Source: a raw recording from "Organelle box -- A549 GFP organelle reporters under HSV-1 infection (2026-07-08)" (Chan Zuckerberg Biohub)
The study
Live A549 human lung adenocarcinoma cells, each well carrying one GFP organelle marker, are left uninfected or given mCherry-tagged herpes simplex virus 1 (HSV-1) at MOI 3 and imaged on a spinning-disk confocal.

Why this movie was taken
It is one field of many in a collection pairing organelle reporters with label-free, viral and nuclear channels; nobody chose it for what it shows. This field is from infected well C5; uninfected wells A5 and D5 are the controls for this marker. Top left: GFP-tagged ATP1B3 (plasma membrane marker), maximum projection that may not span the cells' whole depth. Top right: label-free phase reconstructed from brightfield, one plane. Bottom left: the virus's mCherry, which fills infected cells, one plane. Bottom right: Hoechst (DNA), one plane. Seven frames, at 0, 3, 6, 9, 12, 15 and 18 h after virus was added; 0.351 µm per pixel. Fluorescence is reduced in size and shown with gamma 0.7 and fixed contrast; the brightest parts can saturate. Bleaching, drift and focus are uncorrected, and cells can move, divide or detach unseen between frames.

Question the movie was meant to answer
What, if anything, changes in the plasma membrane marker, cell shape, viral mCherry signal and nuclei over 18 h after HSV-1 is added, and when?

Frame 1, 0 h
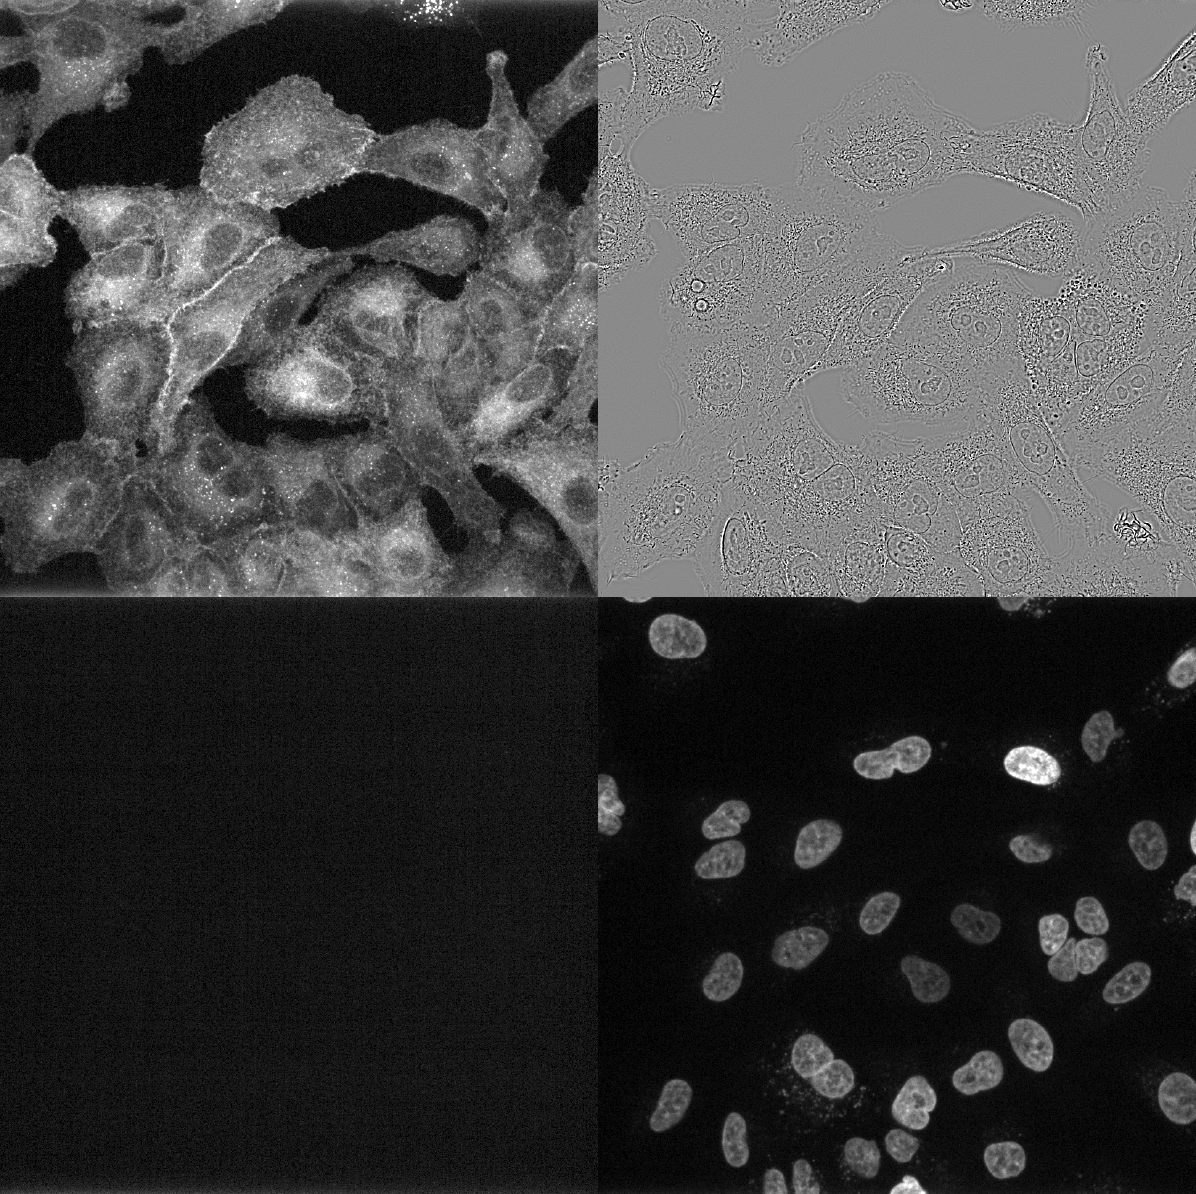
These A549 lung epithelial cells hold their ion gradients with the Na⁺/K⁺-ATPase, and ATP1B3 is one of its β subunits. In other cells, β subunits pair with the catalytic α subunit in the ER and escort it through the Golgi to the surface, so the GFP tag can report both the plasma membrane and the pump's secretory and endocytic traffic. HSV-1 will test that system: it fuses with cell membranes, delivers its genome to the nucleus, and later loads the secretory pathway with its own glycoproteins. The mCherry should appear only once viral genes are expressed.

At 0 h the cells look uninfected. They are flat and spread in a patchy sheet with open gaps, and ATP1B3 outlines some cell contacts and ruffled free edges. It also fills perinuclear regions and scattered puncta, probably ER–Golgi and endosomal pools, although the projection adds upper and lower surface membrane to that haze. No mCherry rises above background, as expected before viral protein has been made. Nuclei are mostly smooth ovals with textured chromatin and dark nucleolar holes. Some are lobed or paired, and one is much brighter, perhaps from higher DNA content or compaction. A tight group of nuclei sits among dense granules or vacuoles, so such features already exist before infection takes hold.

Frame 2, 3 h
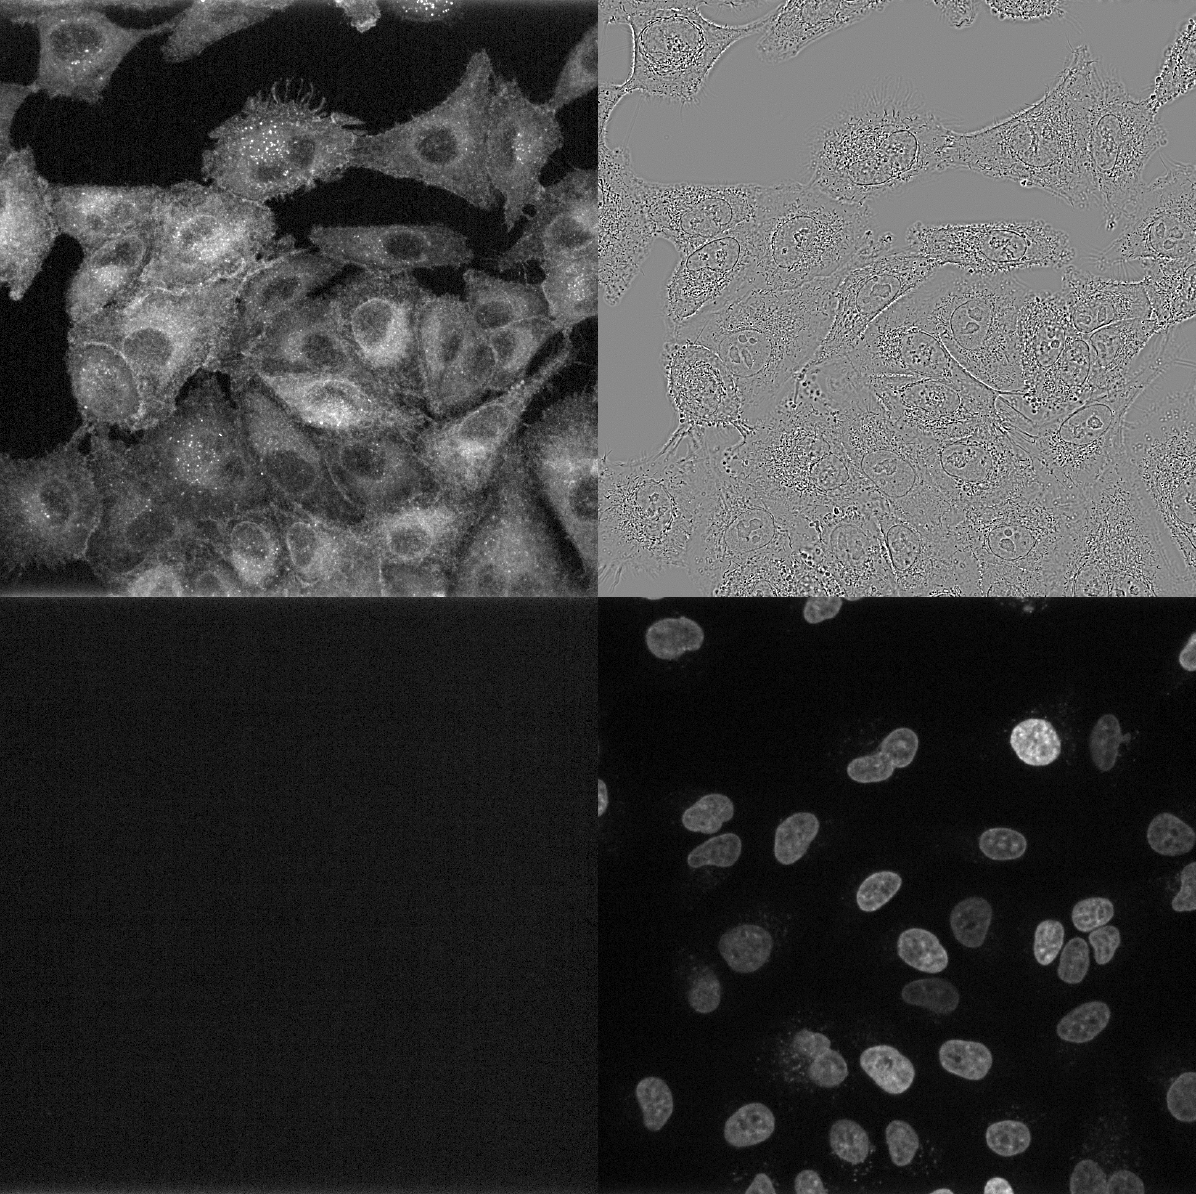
The sheet is still behaving like motile, uninfected epithelium: the cells crawl and exchange neighbours, closing some gaps while opening others, so they cover about 79% of the field as before. mCherry stays at background. In other cells, HSV-1 genomes reach nuclei and immediate-early transcription starts within this time, so the absent signal means only that too little reporter has accumulated to detect, not that entry failed.

The large binucleate cell bordering the upper gap has pulled in its free margin, leaving ATP1B3-positive retraction fibres where membrane still adheres. It also has more bright ATP1B3 puncta beside its nuclei, perhaps because surface membrane was internalised as the cell shrank. A smaller cell at the left edge of the sheet likewise trails fibres. Elsewhere, the strongly outlined contacts of the elongated cell have faded as its neighbours rearranged. Such remodelling also occurs in migrating cells. Uninfected fields gain slightly in cover over this interval, but so does another field of this infected well, so nothing here can yet be assigned to virus. Nuclei keep textured chromatin; the very bright one has become rounder, without clear viral remodelling.

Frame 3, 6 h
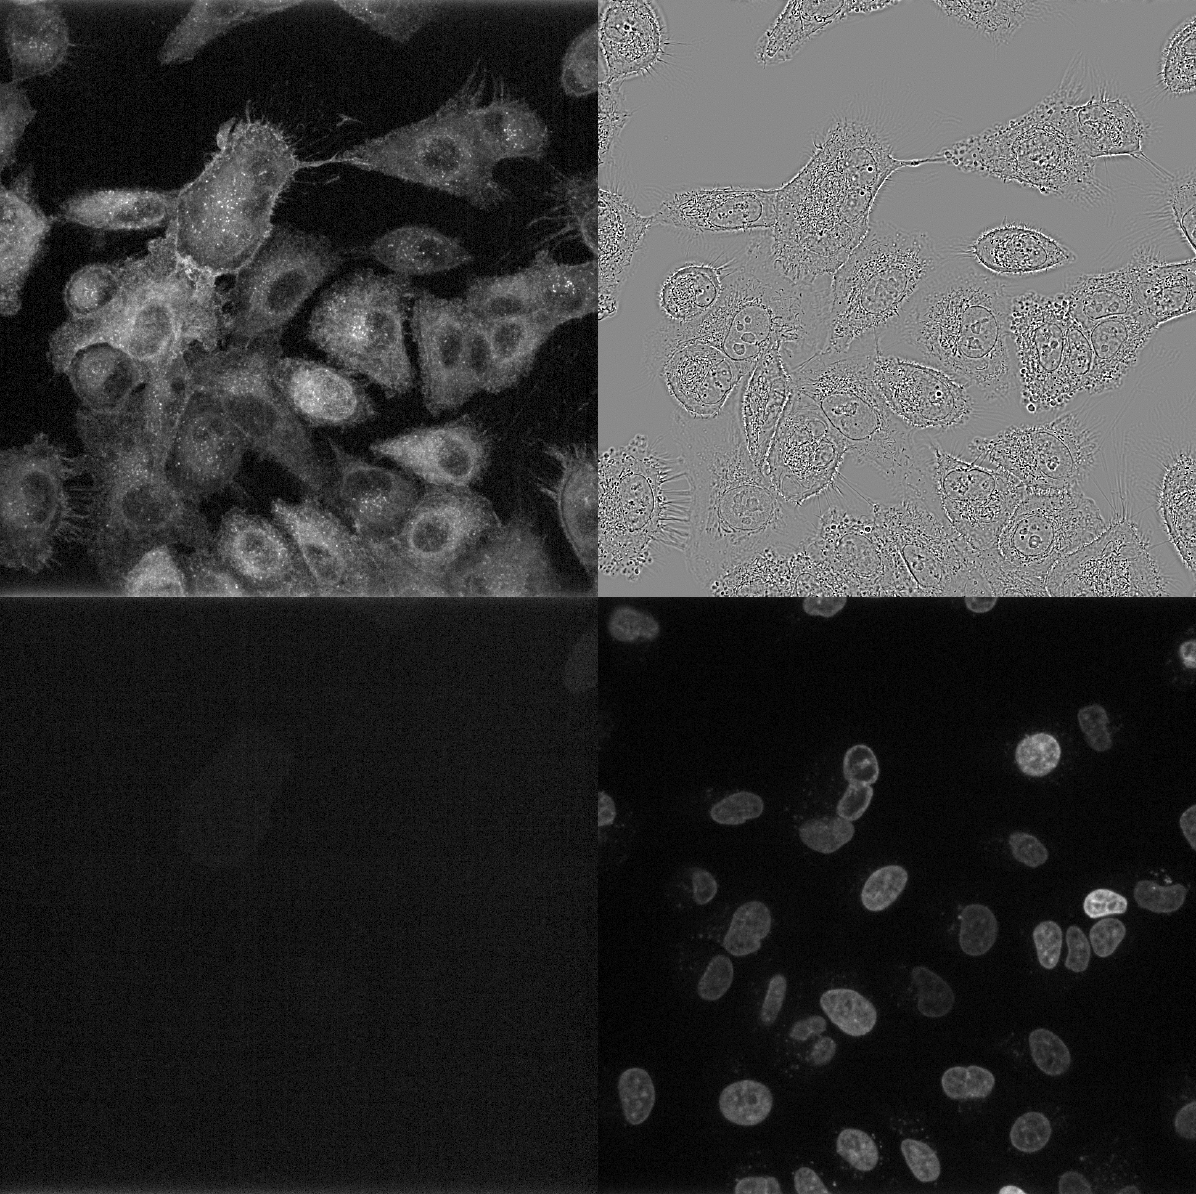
Infection now reports itself: viral gene expression has produced the first detectable mCherry. It is clearest in a cell at the upper right edge, fainter in the large multinucleate cell beside the upper gap, and also just detectable in a cell at the top edge. The upper-right cell and two nuclei of the large cell have Hoechst-bright rims around cleared interiors. In other cells, expanding HSV-1 replication compartments displace host chromatin to the nuclear periphery this way (PMC6832731), so these cells are probably ahead of the rest, whose nuclei mostly keep their texture. The large cell's outline now encloses a third nucleus, still textured, where a separate neighbour's nucleus lay before. The faint mCherry shows no step beside it, so the neighbour may have fused with the large cell, or may lie beneath it.

The sheet now retreats. Cells shrink, some round up, and gaps open between them, leaving ATP1B3-positive retraction fibres and a thin tether from the large cell to its neighbour; cover falls from about 79% to 68%. Many contact outlines weaken, although membrane stays bright around the large cell. Retraction extends to mCherry-negative cells, but four uninfected fields all gain cover over the same interval. Ordinary culture or imaging stress is therefore a poor explanation; infection below detection, or signals from neighbours, fits better.

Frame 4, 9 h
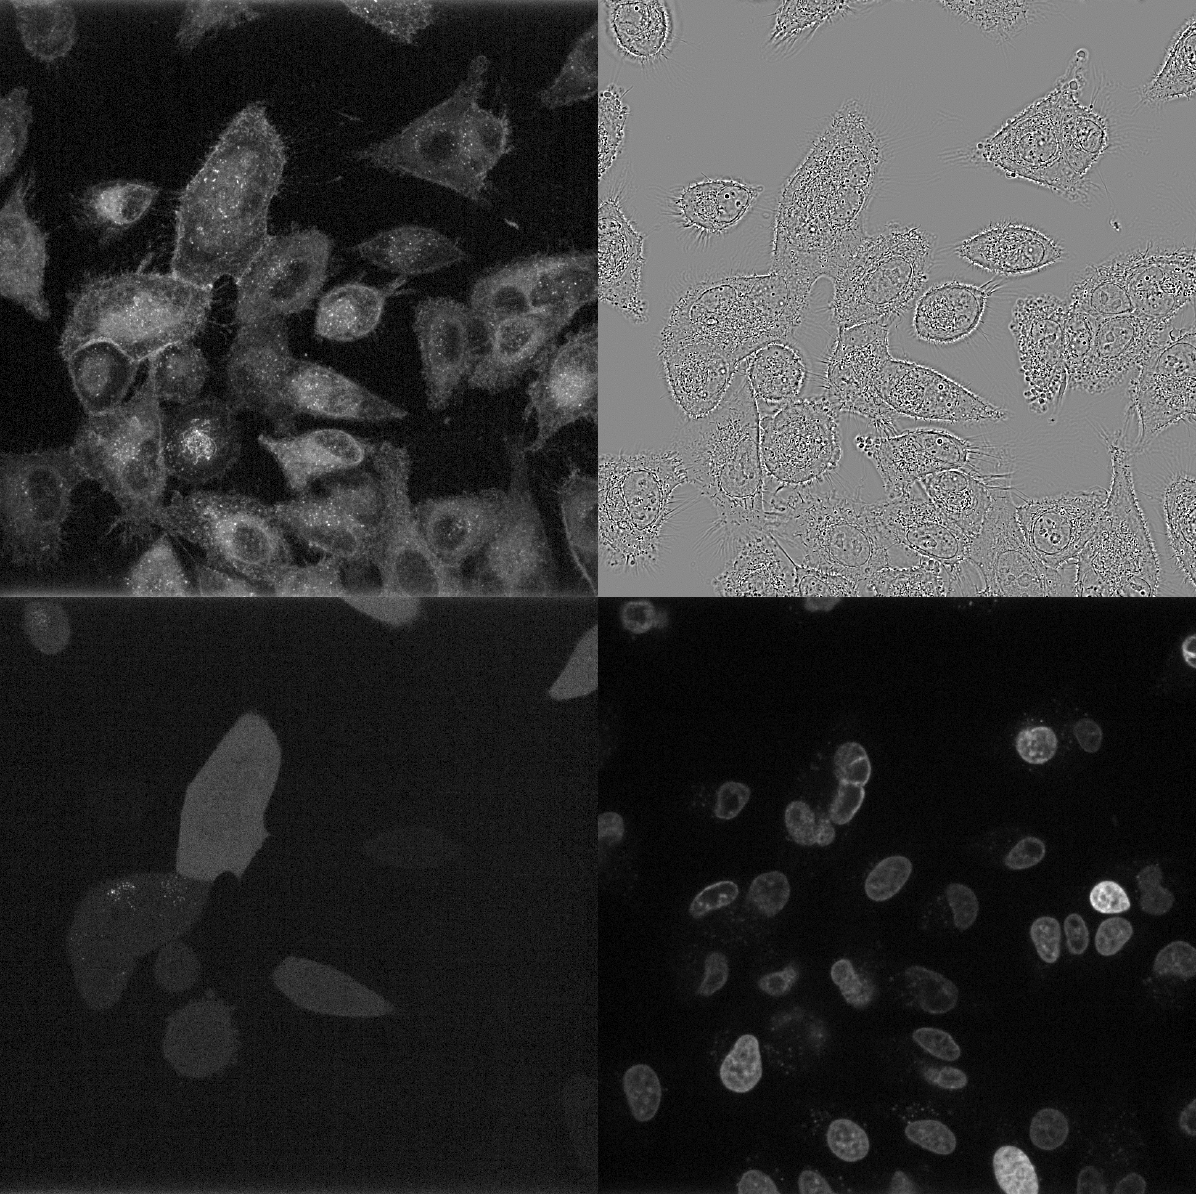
Viral gene expression has become strong but uneven: mCherry rises to similar levels in the three cells that lit first and now fills roughly ten cells, while many neighbours stay at background. Because this spans cells that touch and cells that do not, it probably reflects staggered progress from the original inoculum more than spread; in another HSV-1 reporter system, onset varied between cells by more than 3 h (PMC5671993). Two infected cells, the large one touching the multinucleate cell and one at the upper left, also hold mCherry puncta, possibly viral assemblies or degraded reporter in lysosomes.

Several mCherry-positive cells have rim-bright, cleared nuclei, strengthening the link between infection and chromatin displacement by replication compartments. ATP1B3 responds differently from cell to cell. Two adjoining infected cells keep a sharp membrane boundary, arguing against their complete fusion, whereas a rounded infected cell has a bright ATP1B3 cluster in its centre and a dim periphery. Its pump subunit may be held at the Golgi or internalised: in infected fibroblasts the Golgi compacts and early endosomes gather beside it before late infection (PMC7948757). Rounding also stacks membrane in projection. The large cell's tether has gone, and gaps persist around infected and mCherry-negative cells alike while the uninfected fields keep filling theirs. The retraction therefore goes with the infected well, though not with detectable reporter in each cell.

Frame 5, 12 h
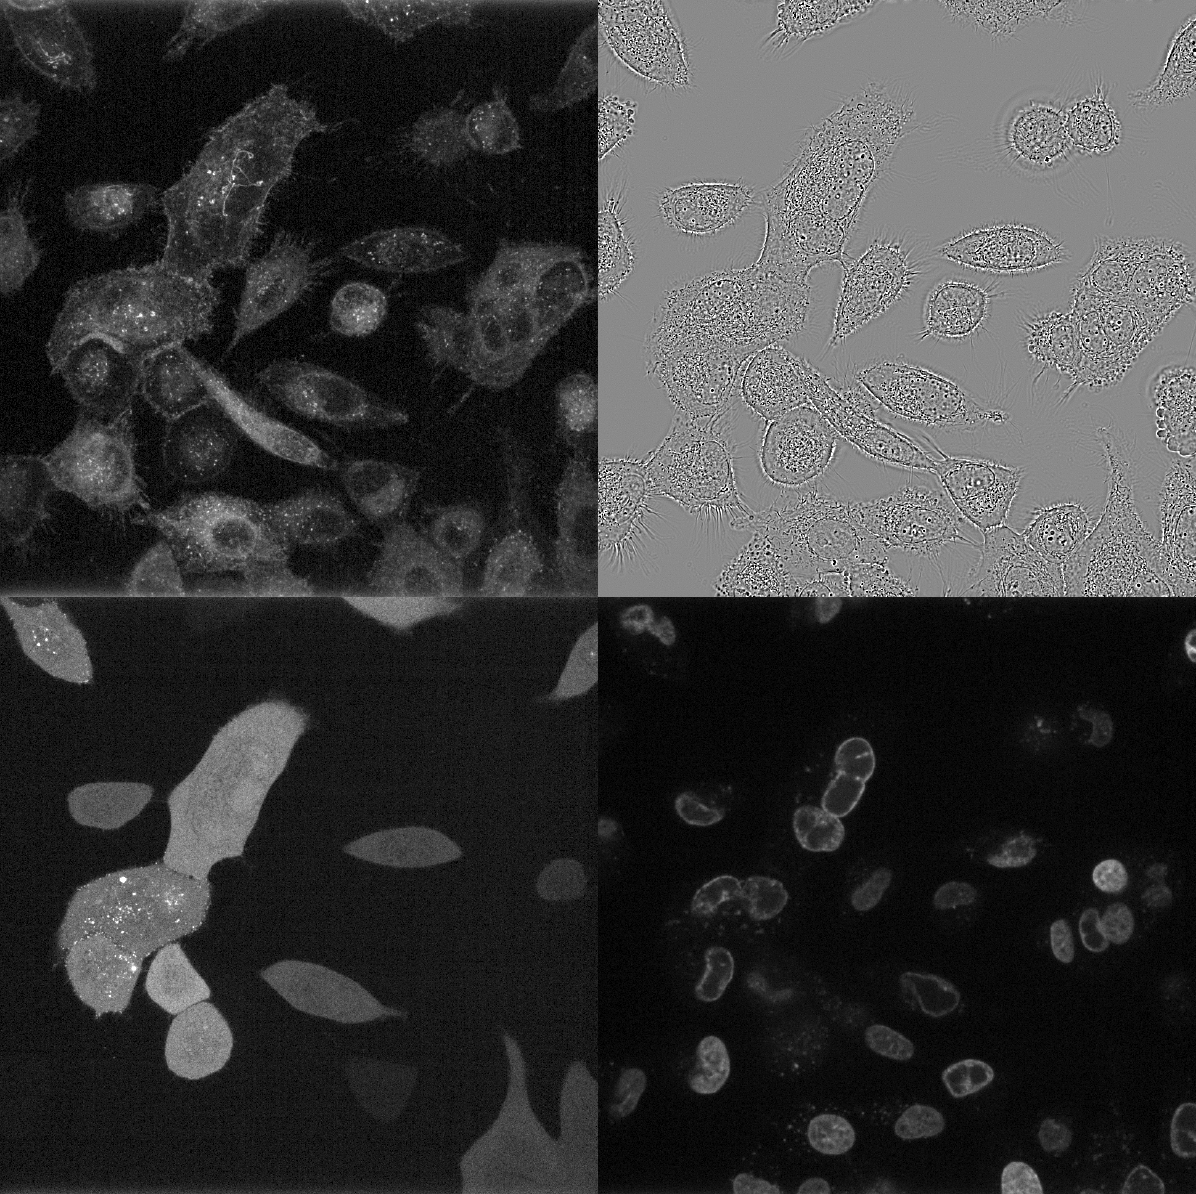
Viral gene expression is now catching up across the field. mCherry rises steeply in cells that were already positive, and the wedge-shaped cell now outshines the large one. It appears in others that were at background, including a long cell at the lower right, bringing the count to about fifteen. Late starters and new spread both remain possible. Dark seams still separate touching infected cells, so most have not fused. In the punctate cell and the neighbour below it, spots grow and multiply, some along the margin, and the upper-left cell's spots brighten too; they could be virion clusters or reporter in endolysosomes.

Two of the large cell's three nuclei are now thin-rimmed and nearly hollow, as expected if replication compartments are expanding. The third, which joined its outline later, is only partly cleared and keeps coarse chromatin, so it lags although it appears to share the same mCherry-filled cytoplasm. The punctate cell's two nuclei are also clearing and enlarging. A faintly positive cell shows the same clearing, so the nuclear change needn't await bright reporter.

ATP1B3 dims along the large cell's edge while bright internal tubules appear, probably endosomal tubules or infolded membrane; nothing like them stands out in the uninfected fields. The rounded cell's central cluster has dispersed, arguing against a lasting Golgi block there. Two mCherry-negative cells at the upper right have rounded, so rounding still isn't specific to detectable infection.

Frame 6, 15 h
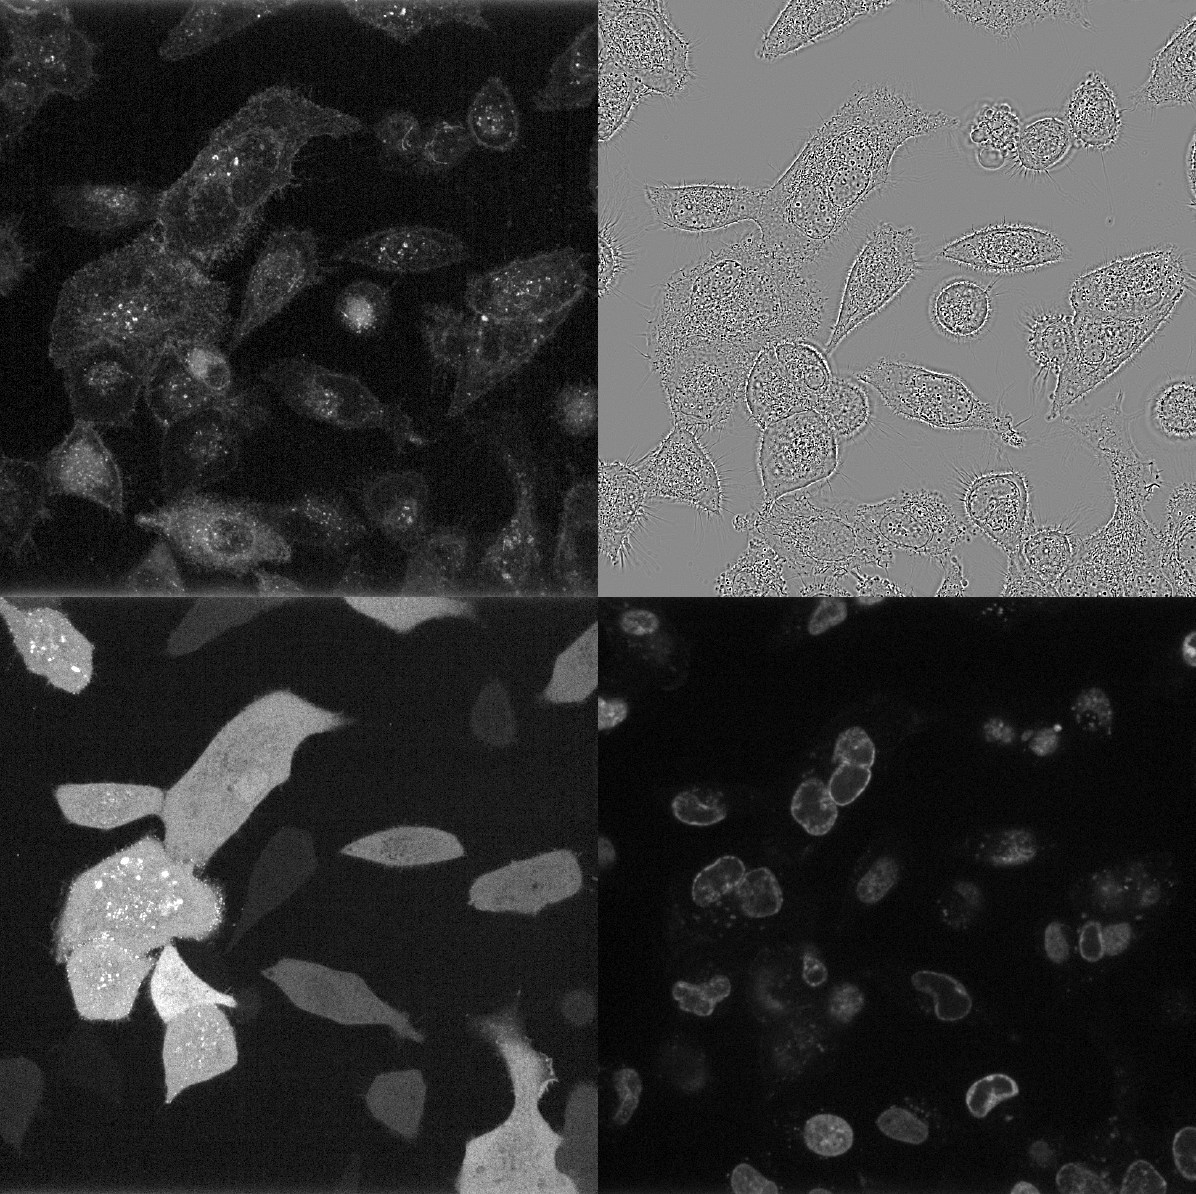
Infected cells move further into late infection while more cells start expressing viral genes. mCherry intensifies in most established cells, and faint signal appears in several that were at background, including the tapered cell right of the large multinucleate one, bringing the count to just over twenty. By now progeny could be reaching neighbours, but slow starters from the inoculum would look the same.

The mCherry spots enlarge and crowd the punctate cell's margins, and they now appear in further bright cells, so they track advanced expression. Marginal ones could be virions at the surface; the large internal ones look more like endolysosomes. The pair's nuclei clear further, and two other infected nuclei become kidney-shaped; indented nuclei also mark the late stage in infected fibroblasts (PMC7948757).

ATP1B3 has dimmed strongly: the mean signal where it is detectable has dropped to about a third of the starting value, against 60–86% retained in four uninfected fields. Bleaching alone is thus too small to explain the loss, and reduced supply, internalisation or degradation probably contribute. The large cell's tubules have given way to puncta, and a newly mCherry-bright cell at the right also gains ATP1B3 puncta, consistent with internalisation.

The upper-right pair is now a group of three, so one of its cells may have divided or broken up. One member is lobulated over small, compact DNA, suggesting death, and lacks detectable mCherry, so infection need not be the cause. The right-hand member has just become faintly mCherry-positive.

